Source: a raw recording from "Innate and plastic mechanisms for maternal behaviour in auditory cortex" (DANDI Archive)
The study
Mouse pups away from the nest emit ultrasonic distress calls, and virgin females can learn to retrieve them while co-housed with a mother and litter. The authors imaged calcium in excitatory or inhibitory neurons of female auditory cortex while playing tones, recorded pup calls and altered calls, to ask how much of the cortex's sensitivity to calls is innate and how experience and oxytocin shape it.

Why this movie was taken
It is one of many recordings, not chosen for what it shows, and may be uneventful. It is a baseline session in a pup-naive virgin (C57BL/6), before co-housing; the same mouse was imaged again later. Pitch-shifted versions of a pup call were played, but sound times are not stored. Single grey panel: in vivo two-photon imaging of a calcium indicator (type not recorded) in excitatory neurons; a cell brightens as calcium rises with firing. 232 frames at about 3.9 per second, 0 to 59.14 s of clip time, an excerpt (raw frames 175-408 of 1220). Running mean of 3 frames (0.8 s), light smoothing, fixed contrast, gamma 0.7. No motion or bleaching correction, so tissue movement or focus change can also alter brightness. Scale not recorded; orientation may be rotated or mirrored.

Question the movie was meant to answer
Do excitatory neurons in the auditory cortex of a pup-naive female change their calcium signal while pitch-shifted pup calls are played, and which cells?

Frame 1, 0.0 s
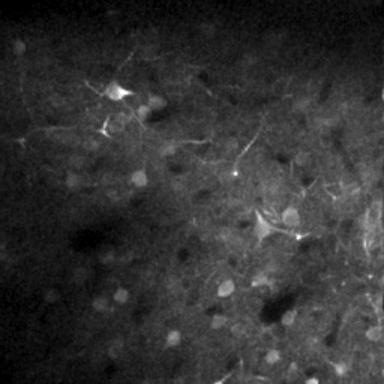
Excitatory neurons of auditory cortex hold very different calcium-signal levels at the start, and one frame cannot say whether the bright ones have just fired or simply express more indicator. The fine dendrites lit around the brightest soma and beside the pyramidal-like cell make some recent firing plausible. These cells receive sound-driven input from the thalamus and from neighbouring cortical cells. When they spike, voltage-gated channels admit calcium, which the indicator binds, so a brief burst appears as a brightening that fades over about a second or more. Local inhibition normally keeps such responses sparse and selective. Shifting the pitch of a pup call tests how far that selectivity tolerates a change in frequency in a female who has never cared for pups.

The labelled somata are scattered through a dim neuropil of fine dendrites and axons, and the dark gaps are probably blood vessels or unlabelled cells. One neuron has a triangular, pyramidal-like body with tapering dendrites, beside a rounder, evenly filled cell; the brightest soma sends out several processes. Several somata look filled rather than ring-shaped, which may mean indicator has entered the nucleus; in mouse somatosensory cortex nucleus-filled neurons became more common with long GCaMP expression and responded less to whisker stimulation (PMC9699699). The bright points along dendrites could be branch points, processes crossing the plane or recently active segments. Only changes from this baseline, in individual cells, will indicate activity.

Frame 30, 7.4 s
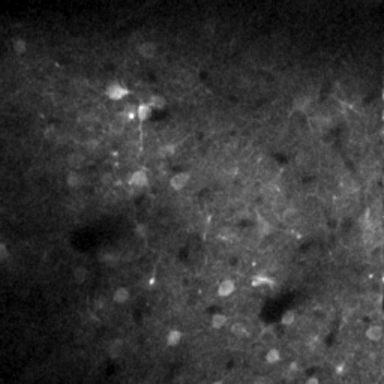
Small groups of excitatory neurons fire at different moments, and then a broad part of the cortex raises its calcium signal together near 7 s. The pyramidal-like cell, its dendrites and its round neighbour dim progressively from the start, as does the oblique dendrite ending in a bright point, which suggests several cells were already active when the clip began. Around 5 s a soma above the brightest neuron becomes visible, then weakens, and a dendrite deep in the dim region lights up and is fading by 7.4 s.

From about 6.7 to 7.4 s the diffuse neuropil brightens by roughly 20%, most strongly in the upper and middle field. Over the same half second the round cell beside the dark gap rises with its descending process, a previously faint soma beside the one above the large gap stands out, and faint outlines appear of a small soma above it and of a distant soma with two descending dendrites. Reference somata and the vessel-like gaps keep their places and brightness, so shared input that drives many fine processes at once is likelier than a focus shift. Calcium entry during spiking, then buffering and extrusion, would explain these rises and slower falls. A single such event could be evoked by a pup call or be spontaneous.

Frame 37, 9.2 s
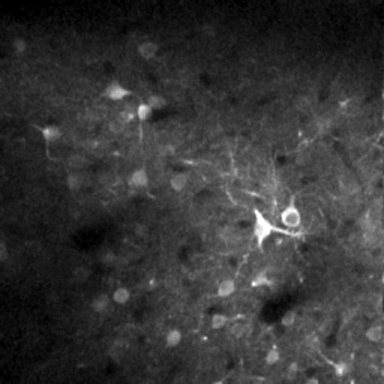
Two neighbouring excitatory neurons begin to fire strongly, probably in bursts. Both were already faintly outlined at 7.4 s, so a large calcium rise explains their brightening better than cells drifting into focus. The large cell with thick dendrites is clearly rising by 8.7 s, when its round neighbour is only a faint ring; both are still climbing at 9.2 s. Its dendrites light up with its soma, as expected if back-propagating spikes open dendritic calcium channels, though synaptic input could contribute. The neighbour's dark nucleus shows indicator kept to the cytoplasm, so the filled look of other somata does not apply to every cell.

A distant soma with two processes had begun rising around 7.9 s, and another near the lower edge brightens along a dendrite, while the descending process of the round cell by the dark gap fades. Recruitment is therefore sparse and staggered. Shared input or local connections could link the adjacent pair, but a call response remains unproven. Fine processes that appear or vanish elsewhere may partly reflect a slight focus shift.

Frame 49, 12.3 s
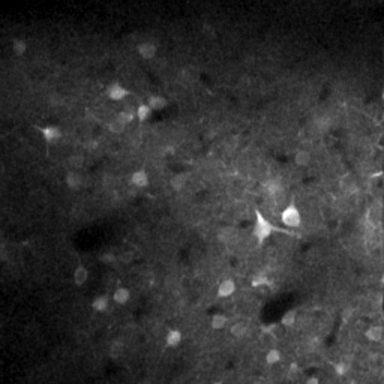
The bursting pair passes its peak and begins clearing calcium. The large cell and its neighbour are brightest around 9.7–10.2 s, together with a web of fine dendrites above them and a beaded process descending from the large cell. These thin branches fade almost completely by 12.3 s while both somata stay bright, as expected if their high surface-to-volume ratio lets pumps and exchangers remove calcium faster.

The round neighbour corrects my earlier note: its nucleus, dark at 9.2 s, fills in by about 10.2 s and stays filled as the cell dims, so indicator is probably present there too. Calcium probably spreads into the nucleus through its pores and clears slowly, although display saturation near the peak or a small focus shift could contribute. A faint ring-shaped soma with an ascending process appears beside the large dark gap at 12.3 s, possibly at the same early stage. Activity remains sparse, and nothing here ties it to a call.

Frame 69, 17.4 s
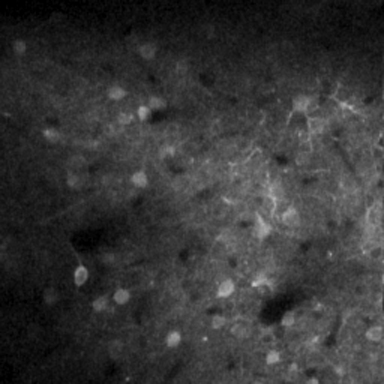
The bursting pair continues to clear calcium: both somata dim steadily from 12.3 s and are faint by 17.4 s, about seven seconds after their peak. Such a long tail probably combines calcium extrusion, slow indicator unbinding and perhaps some continued spiking.

The ring-shaped soma beside the large gap fires twice over the same period. It brightens with a dark nucleus near 13 s, evens out to a faint grey disc by about 14 s, then from 16.4 s returns more strongly as a ring with its ascending process. The return of the ring with each rise, in one place, fits calcium climbing first in the cytoplasm and only later in an indicator-containing nucleus.

That second firing coincides with a new broad event. From about 16.9 to 17.4 s the neuropil of the upper and middle field brightens, short dendrites light up around and above the fading pair, and a soma with two descending dendrites stands out. The same soma was faintly outlined during the diffuse brightening near 7.4 s, ten seconds earlier, so the cortex appears to repeat a response. The outline of the hexagonal soma nearby weakens, so a small focus change may contribute, but other somata and vessel outlines hold steady. Shared input, sound-driven or spontaneous, is the likelier cause.

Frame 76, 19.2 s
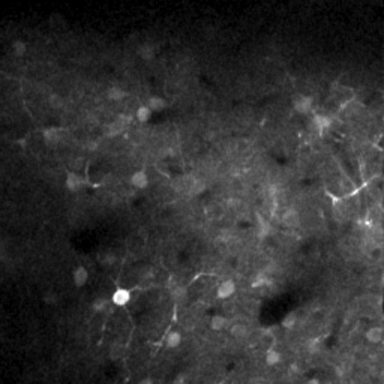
Several separated groups of excitatory neurons raise calcium in the second after the broad neuropil rise, which peaks near 17.7 s. The round soma below the large gap gives the clearest case: it was already in view at the same place, begins to rise at about 17.7 s, then brightens strongly with its radiating dendrites and is still bright at 19.2 s, probably reflecting a burst of spikes that also invades the dendrites.

Dendrites around a faint neighbouring soma light up over the same period, as do a curved dendrite beside the lower soma of a touching pair and a thick forked dendrite across the field. That lower soma itself climbs from about 18.2 s, and another soma with several processes follows by about 18.9 s. The soma with two descending dendrites, which led, is already fading as these later cells rise. Such an order fits a brief shared drive followed by local spread, whether it began with a call or with spontaneous cortical activity.

The ring-shaped cell's nucleus fills as its rim dims, and by about 18.7 s the soma is evenly bright. Delayed calcium in an indicator-containing nucleus explains this better than movement. Other fine processes vanish, so a small shift of the tissue may expose some dendrites, but the many somata that stay fixed and steady argue against a large one.

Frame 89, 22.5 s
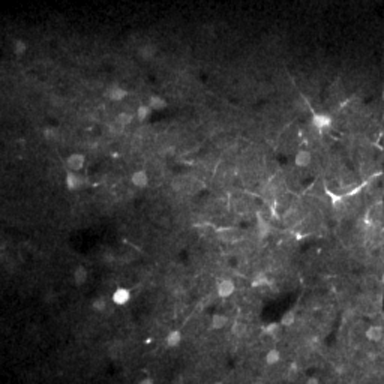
Several excitatory neurons raise calcium in succession while the earlier burst clears. The round soma below the large gap stays bright, but its dendrites fade over about two seconds, again fitting faster calcium removal from thin branches. The upper cell with several processes keeps rising to about 21 s, its long process strengthening by 19.7 s, then begins to dim.

The lower soma of the touching pair fires in the same period. It climbs in place to about two and a half times its resting signal near 20.3 s, with an oblique dendrite that fades before the soma, and a soma against the lower vessel-like gap brightens at about 20.2 s. The hexagonal soma beneath the multi-process cell, faint at 19.2 s, returns as a ring at 20.2 s and evens out by about 21.5 s. It had already been visible as a faint ring near 15 s, so renewed firing is likelier than a new cell, and the repeated ring-to-filled pattern supports delayed calcium entry into an indicator-containing nucleus.

The triangular soma rises modestly from 20.2 s, then weakens as a wider web of dendrites lights up around it at 22.0–22.5 s. That mismatch suggests much of the web belongs to other cells, probably with somata outside the plane. At 22.5 s the upper cell of the touching pair appears as a ring while its partner fades. The staggered timing gives no clear evidence of one shared response.

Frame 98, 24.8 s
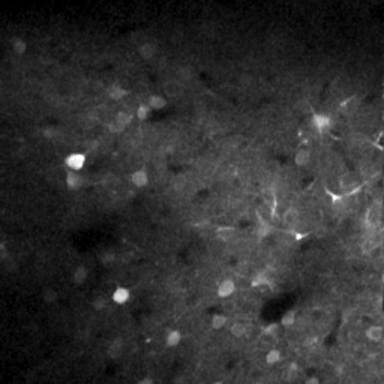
One excitatory neuron fires strongly while the cell touching it, which had fired about two to three seconds earlier, only goes on clearing calcium. The two neighbours are therefore active at different times rather than one being silent. The upper soma, a grey ring at 22.5 s, has a bright rim by 23.0 s, fills across its nucleus by 23.6–24.1 s and is still bright at 24.8 s, about seven times its earlier level. The steady position and slow dimming of the lower cell make a burst of spikes likelier than movement into focus. This is another ring-to-filled sequence, strengthening the idea that calcium reaches an indicator-containing nucleus slightly after the cytoplasm, though display saturation could hide a remaining rim.

Elsewhere calcium is falling: the round soma below the large gap dims slowly, and the upper multi-process cell loses most of its long branch. The dendritic web and thick forked dendrite weaken from about 23.6 s. Thin branches clear calcium quickly, but with faint new ring outlines appearing among them, a small focus shift probably contributes. A lone burst cannot be assigned to a call.

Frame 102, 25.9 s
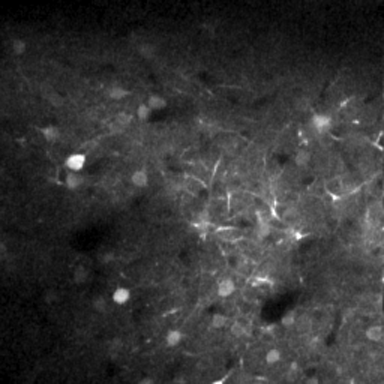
Dendrites in the middle of the field brighten together while most somata do not, so the calcium rise is probably mainly in branches of cells whose bodies lie outside the plane. The first branches strengthen at 25.3 s, and by 25.6–25.9 s many short, separate segments are bright. Such near-simultaneous entry fits shared synaptic input or spikes spreading back from several cells, and resembles the earlier web around 22 s.

The same rise reaches beyond this cluster: a small soma near the touching pair brightens with its processes, and a thick dendrite appears at the lower edge. A curved process above the recently bursting cell also appears, but about two seconds after that soma's rise, so it is hard to attribute to that burst. The soma itself stays bright, still slow to clear.

Several somata dim slightly and a faint ring among the dendrites is lost, so a small focus shift probably adds to the effect. A call response remains possible but untested.

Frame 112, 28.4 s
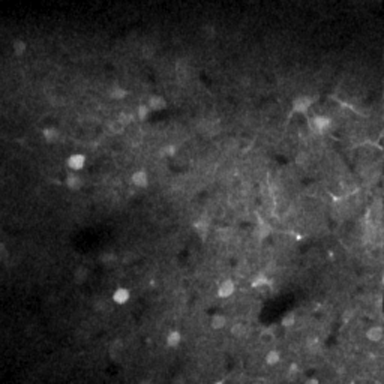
The cortex repeats its broad response for a third time, about ten seconds after the second, as the dendritic web subsides. The separate branches in the middle of the field weaken from 26.4 s and most are gone by 27.6 s, while the recently bursting soma of the touching pair dims only slowly, again fitting faster extrusion from thin branches.

Between about 27.1 and 27.9 s the diffuse neuropil brightens by roughly 12%. The soma with two descending dendrites, above the multi-process cell, rises to more than twice its resting signal with its whole dendritic arbor, and the small soma near the one above the large gap brightens with its oblique dendrite. Both did the same near 7.4 and 17.7 s. Three events spaced ten seconds apart, each with the same two cells and a diffuse rise, are what a regularly timed sound would produce, though a slow intrinsic rhythm or a movement triggered by the sound could also recur.

One central dendrite is seen along more of its length as its bright base fades, and other fine processes swap, so a small change of depth may add to the picture. It does not explain the event well, because the reference somata and vessel outlines barely change as the neuropil brightens.

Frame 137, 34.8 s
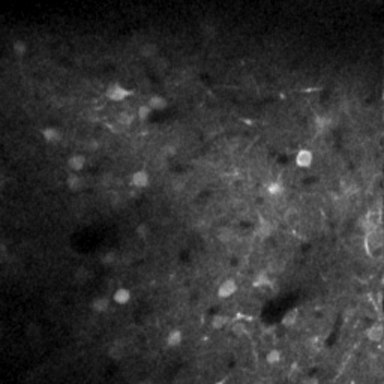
The hexagonal neuron beside the small vessel-like gap, which had fired near 20 s, fires in two further episodes about four seconds apart. Its soma is barely visible at 29.4 s, a bright ring at 30.5 s and evenly filled by 31.7 s, then dims before its rim brightens again at 34.8 s. Its fixed position makes renewed spiking likelier than movement. The repeat of rim first, centre later within one cell strengthens the idea that calcium reaches the nucleus after the cytoplasm.

Other cells follow different courses. A nearby soma with an ascending dendrite lights up by 31.7 s, stays bright to about 33.8 s and is fading, dendrite first, as its neighbour fires again. The neuron that was brightest at the start of the clip, faint since about 18 s, rises again from 31.7 s to a peak near 33.8 s, with short processes brightening around it. Meanwhile the upper cell of the touching pair clears almost to its neighbour's level. None of these rises is accompanied by a strong diffuse brightening like those at 7, 17 and 27 s, so they look more like separate bursts than another broad response. Fine processes swap throughout, so small depth shifts probably persist.

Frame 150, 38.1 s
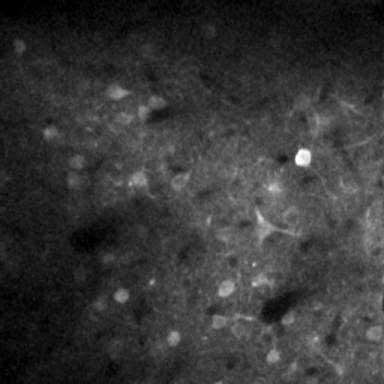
A fourth broad response begins on the same ten-second spacing, and the neuron beside the small vessel-like gap fires within it. That neuron's rim fills in by 35.8 s and the soma dims to about 37.1 s, then rises from about 37.6 s to its brightest level near 38.1–38.4 s, evenly filled. Its three latest episodes come three to four seconds apart, but only this one coincides with the diffuse neuropil rise, so that spacing does not match the broad responses and may reflect bursting of its own.

From about 37.4 to 38.1 s the neuropil brightens and the soma with two descending dendrites is faintly outlined again, as at 7.4, 17.7 and 27.9 s. The branched neuron, the large cell with thick dendrites that burst near 10 s, starts to climb at about 37.9 s, its soma and dendrites together, as expected if spikes spread back into them. A ring-shaped soma beside the one above the large gap emerges in this half second. The recurrence makes a timed sound a more plausible trigger than chance coincidence.

A slight depth shift probably contributes, because a beaded process below the branched cell disappears by 36.4 s and other fine processes swap. Meanwhile the soma with the ascending dendrite and the neuron brightest at the start of the clip keep clearing calcium.

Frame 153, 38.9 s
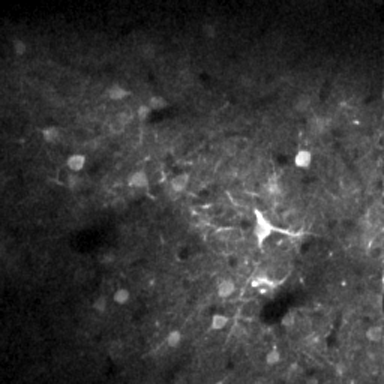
The branched neuron is now firing hard, probably in a burst, as part of a wider event that began with the fourth diffuse neuropil rise. Its soma and thick dendrites climb together at every step from 38.1 to 38.9 s without moving, which favours calcium entry over a focus shift. The base of its upper dendrite is at least as bright as the soma, fitting back-propagating spikes or strong dendritic input. This is the cell that burst near 10 s together with its round neighbour, but the neighbour now barely changes, so the two are not obligatory partners.

A web of short dendrites beside it, a curved process by the vessel-like gap below and radiating branches further down rise over the same 0.8 s. The soma beside the one above the large gap and a soma with a process toward the lower gap brighten too. Across the field, the upper cell of the touching pair fires again while its lower partner stays dim, as the lower cell fired without the upper one near 20 s. Shared input is plausible, and its ten-second spacing from earlier broad responses points toward a timed sound. The neuron beside the small gap, which had led, is already dimming slightly.

The soma with two descending dendrites has already faded, earlier than after the previous broad rises, and a process below the dimming neuron has vanished, so depth shift may explain part of the change.

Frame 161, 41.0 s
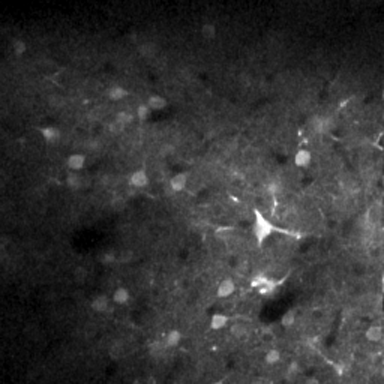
The wider event is ending: calcium leaves the fine branches within one to two seconds, while the branched neuron's soma and thick dendrites stay bright. The web of short dendrites beside it fades from about 39.7 s and is mostly gone by 41.0 s, and the surrounding neuropil dims too. Fast extrusion from thin processes fits this, though continued spiking may help keep the soma high. The neuron beside the small gap and the upper cell of the touching pair dim gradually, with no further episode in either.

Some cells rise a second time as the event closes. Around 39.9–40.2 s the soma with a process leading toward the lower vessel-like gap and the triangular soma near the web, both of which had brightened at about 38.7 s and dipped, climb higher than before and then weaken; a distant soma with short processes brightens with them. Renewed spiking in a few cells after a first shared rise would explain this.

Depth shift probably persists: the radiating lower branches vanish by about 39.9 s, as differently oriented processes emerge above the branched cell and elsewhere. The second rise comes too long after the broad neuropil onset, about two and a half seconds, to be tied to the same trigger with confidence.

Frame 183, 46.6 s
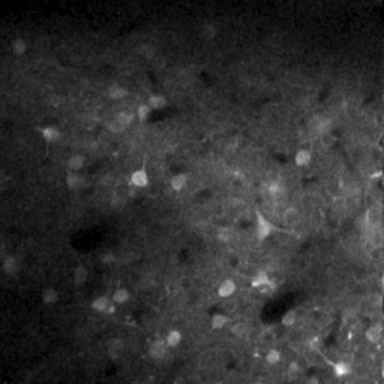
The last widespread event gives way to a handful of separately active excitatory neurons. The branched neuron clears much of its calcium by about 43.8 s, then more slowly, its thick dendrites fading with the soma, as if its burst has ended. Above it, a neighbouring soma and a wide dendritic web light up at 42.0–42.8 s and largely fade by 43.8 s, again fitting quick extrusion from thin branches.

The cell in the lower corner fires over the same period: its soma and oblique dendrite peak together, and the soma takes nearly six seconds to halve against just over one for the dendrite. At 43.8 s the soma above the large gap brightens abruptly with its ascending dendrite; its rim is brighter at first and its centre evens out by 44.8 s. The ring-shaped soma beside the large gap brightens again in its known place, and so does the neighbour of the round soma, so faint outlines returning there are probably renewed activity. At 44.8–45.6 s the neuron beside the small vessel-like gap fires once more, and the soma beside the one above the large gap rises with it.

The upper cell of the touching pair has cleared to about its partner's level. Fine processes vanish elsewhere, so small depth shifts may continue. These firings fall between the broad ten-second responses, so they are probably ongoing activity, though a late response to sound cannot be excluded.

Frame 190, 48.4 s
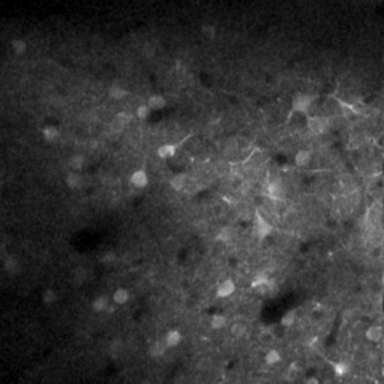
The cortex gives its fifth broad response, again about ten seconds after the last, following about a second of near quiet. From about 47.6 s the diffuse neuropil brightens by roughly 20% within a second. A small soma above the one still clearing its calcium rises with its oblique dendrite to more than twice its resting signal at 48.4 s, and the soma with two descending dendrites above the multi-process cell lights up with its arbor. Short dendrites sharpen around the triangular cell over the same half second.

The first two cells brightened in the same way near 7.4, 17.7 and 27.9 s, and more weakly near 38 s. So regular a recurrence, with a diffuse rise each time, is best explained by a timed sound that drives shared synaptic input, although the call variant played is unknown. Returning to the same depth every ten seconds is a weaker explanation, because vessel outlines and reference somata stay nearly constant through the rise; a movement evoked by the sound could still add to it.

Two round somata dim and lose definition as the new structures emerge, while fine processes elsewhere vanish, so a small shift is possible. The soma above the large gap and the lower-corner cell continue to clear calcium.

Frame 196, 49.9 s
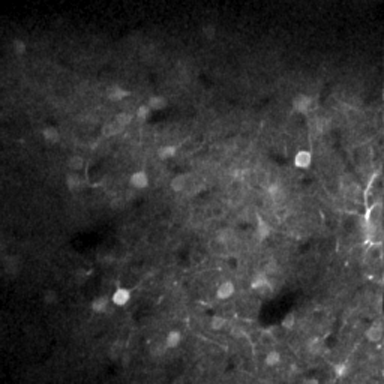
Two separate excitatory neurons fire strongly while the 48.4 s response fades, and both have fired before. The round soma below the large gap, which burst near 18 s, starts to rise by about 48.6 s, and the polygonal soma beside the small vessel-like gap, the neuron that fired repeatedly between 30 and 45 s, by about 49.2 s. Both climb through 49.9 s without moving, and the round cell's immediate neighbour stays much dimmer, so bursts of spikes are likelier than a focus shift. The round cell has now twice begun to rise within about a second of a broad neuropil peak. The polygonal cell was evenly grey and now has a rim brighter than its centre, as expected if calcium rises in the cytoplasm before reaching an indicator-containing nucleus.

A thick dendrite at the field's edge brightens along its branches over the same second, most strongly at its branch point. It could carry back-propagating spikes or synaptic input, although movement into the plane may help reveal it.

The small cell with the oblique dendrite dims, dendrite included, and the thick dendrite in the upper field fades. A narrow vessel-like gap shortens as fine processes swap and the tissue shifts slightly, so depth may have changed too. The near-coincident rises suggest shared drive that could follow the 48 s response, but two firings of the round cell in five broad responses do not establish that.

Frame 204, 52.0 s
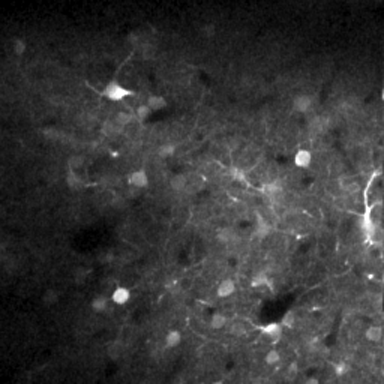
Strong calcium rises spread to more excitatory neurons, in a staggered order. The thick edge dendrite led, and the region at its base fills in by about 50.9 s between upper and lower branches. It is therefore probably a neuron's soma, and I was wrong to treat the structure as a dendrite alone. The soma's larger volume could make its calcium rise later.

The neuron that was brightest at the start of the clip, and rose again near 34 s, is faint at 49.9 s and climbs in place with its dendrites by 50.7 s, as expected from a burst that invades them. The soma against the lower vessel-like gap, which had brightened near 20 s, rises over the same period. The polygonal cell's centre fills by about 50.7–50.9 s, again consistent with delayed nuclear calcium.

A central dendritic web joins only at 51.7–52.0 s, so one synchronous response is unlikely. The narrow vessel-like gap lengthens again as fine processes swap, so depth shift may help expose the web. These rises begin two and a half to five seconds after the last broad neuropil onset and do not repeat after earlier ones, so no call can be assigned.

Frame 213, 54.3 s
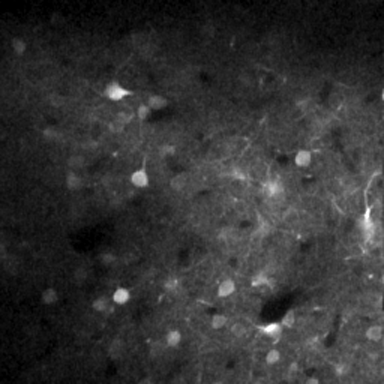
One excitatory neuron fires again while the wider activity of 49–52 s declines. The soma above the large gap brightens with its ascending dendrite by 52.7 s, as it did at 43.8 s. Its rim again leads and its centre evens out by 53.8–54.3 s, supporting delayed nuclear calcium. The soma stays in place and dim cells around it barely change, so a burst of spikes is likelier than refocusing.

The central dendritic web peaks near 52.7 s and largely fades by 54.3 s, leaving a diffuse glow at its branching centres, perhaps somata just outside the plane. A beaded process near an unchanged soma follows the same course, so its calcium probably came from another cell or from local input. The pyramidal-like cell loses its dendrites before its soma, again fitting faster clearance from thin branches, and the polygonal and edge neurons dim.

New fine processes and a faint soma to one side of the round cell emerge, so depth shift probably contributes. No call can be assigned.

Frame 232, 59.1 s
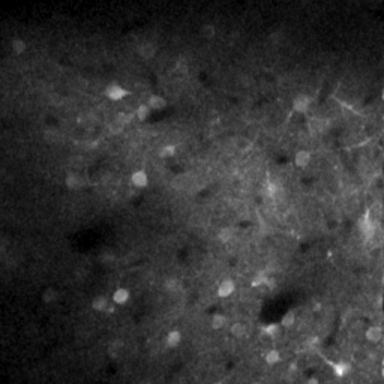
A sixth broad response closes the clip, about ten seconds after the fifth. From about 57.8 to 58.7 s the neuropil brightens by roughly 13%, and the soma with two descending dendrites and the small soma with the oblique dendrite rise again. Both have now brightened at about 7.5, 17.8, 27.9, 38, 48.5 and 58.8 s, the fourth time weakly. The interval is close to 10.2 s throughout, which fits regularly timed sounds; three other recordings of this dataset, from three other mice, show neuropil rises on the same cycle of imaging frames. A movement evoked by the sound could add to the change, because fine processes again swap.

The neuron in the lower corner keeps its own timing. Its soma, faint at 54.3 s, begins to rise near 56 s, before the neuropil does, is bright with its oblique dendrite by 56.8 s, and both have dimmed by 59.1 s, the dendrite more. It repeats the soma-and-dendrite pattern of 42–44 s, so renewed spiking that invades the dendrite is likely. The polygonal and edge neurons and the cell against the lower vessel-like gap dim in place, and the soma above the large gap loses its ascending dendrite before its body, again fitting faster clearance from thin branches.

Across the clip, many excitatory neurons fire sparsely at irregular times, while two cells and the neuropil probably respond to the sounds. Which pitch drove them cannot be told.

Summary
Excitatory neurons in auditory cortex integrate thalamic and local input. When they spike, calcium enters and the indicator brightens; pumps, exchangers and slow unbinding then shape a decay lasting seconds. Two kinds of activity appear here. The first is a broad, regular response: diffuse neuropil brightens by about 12–22% within a second at roughly 7, 17.5, 28, 38, 48 and 58 s, and a soma with two descending dendrites and a small soma with an oblique dendrite rise each time, weakly at 38 s. The second is sparse, irregular firing of individual cells. An adjacent pair burst at 9–10 s; its larger, branched member fired again near 39 s without its neighbour. The round soma below the large gap fired at 18 and 49 s. The lower cell of a touching pair fired near 20 s and the upper near 23 and 39 s. One polygonal neuron beside a small gap fired near 20, 31, 35, 38, 45 and 50–52 s. The neuron brightest at the start rose again near 34 and 51 s, and the lower-corner cell fired near 42 and 57 s. Thin dendrites lost half their rise in 1–2 s, somata usually in 3–6 s. Small shifts probably exposed or hid some processes.

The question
Probably yes, for the neuropil and two cells. Sound times are not stored, but the broad rises recur every 40 imaging frames (10.2 s), and neuropil rises fall at the same point of that cycle in three of five other recordings, each from a different mouse. Shuffling the timing makes this unlikely by chance (p < 0.001), so a common sound schedule is the likeliest cause. The soma with two descending dendrites and the small soma with the oblique dendrite follow all six cycles. Reference somata changed by 10% or less across these rises and sideways movement stayed under a tenth of a soma's width, so focus shift alone explains them poorly, though a sound-evoked movement could add.

Other cells follow the cycle only sometimes: the round soma after the second and fifth rises, and the polygonal, branched and upper touching cells with the fourth. Different pitch variants might explain this, but so might chance. The remaining bursts fall elsewhere in the cycle and are probably ongoing activity. Pitch preference cannot be judged without knowing which variant was played. Any response seen here precedes co-housing, but one recording cannot establish how much sensitivity to calls is innate, or whether other sounds would do the same.

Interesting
First, the same two neurons answer every cycle while most neighbours answer rarely or never. They might tolerate pitch change, or respond to any sound or to a movement it triggers; confidence in the timing is high, in the cause moderate. Logged sound identities, tone controls and a motion sensor would separate these.

Second, several somata brighten at the rim and even out across the centre over about a second, repeatedly in the polygonal neuron. The centre reaches half its rise up to about 0.35 s after the rim, and in the soma above the large gap there is almost no lag. Delayed calcium entry into a nucleus containing indicator could explain it; confidence is moderate, since the delay is about one imaging frame and smoothing, saturation and focus contribute. Faster, unsaturated imaging with nucleus-excluded and nuclear-targeted indicators would test it.

Third, webs of dendrites brighten together off the sound cycle while few visible somata do (25.3–25.9 and 51.7–52.7 s). This might reflect clustered input or spikes from out-of-plane cells; confidence is low because depth may have shifted. Motion-corrected volumetric imaging with a static structural marker would reveal the parent cells.

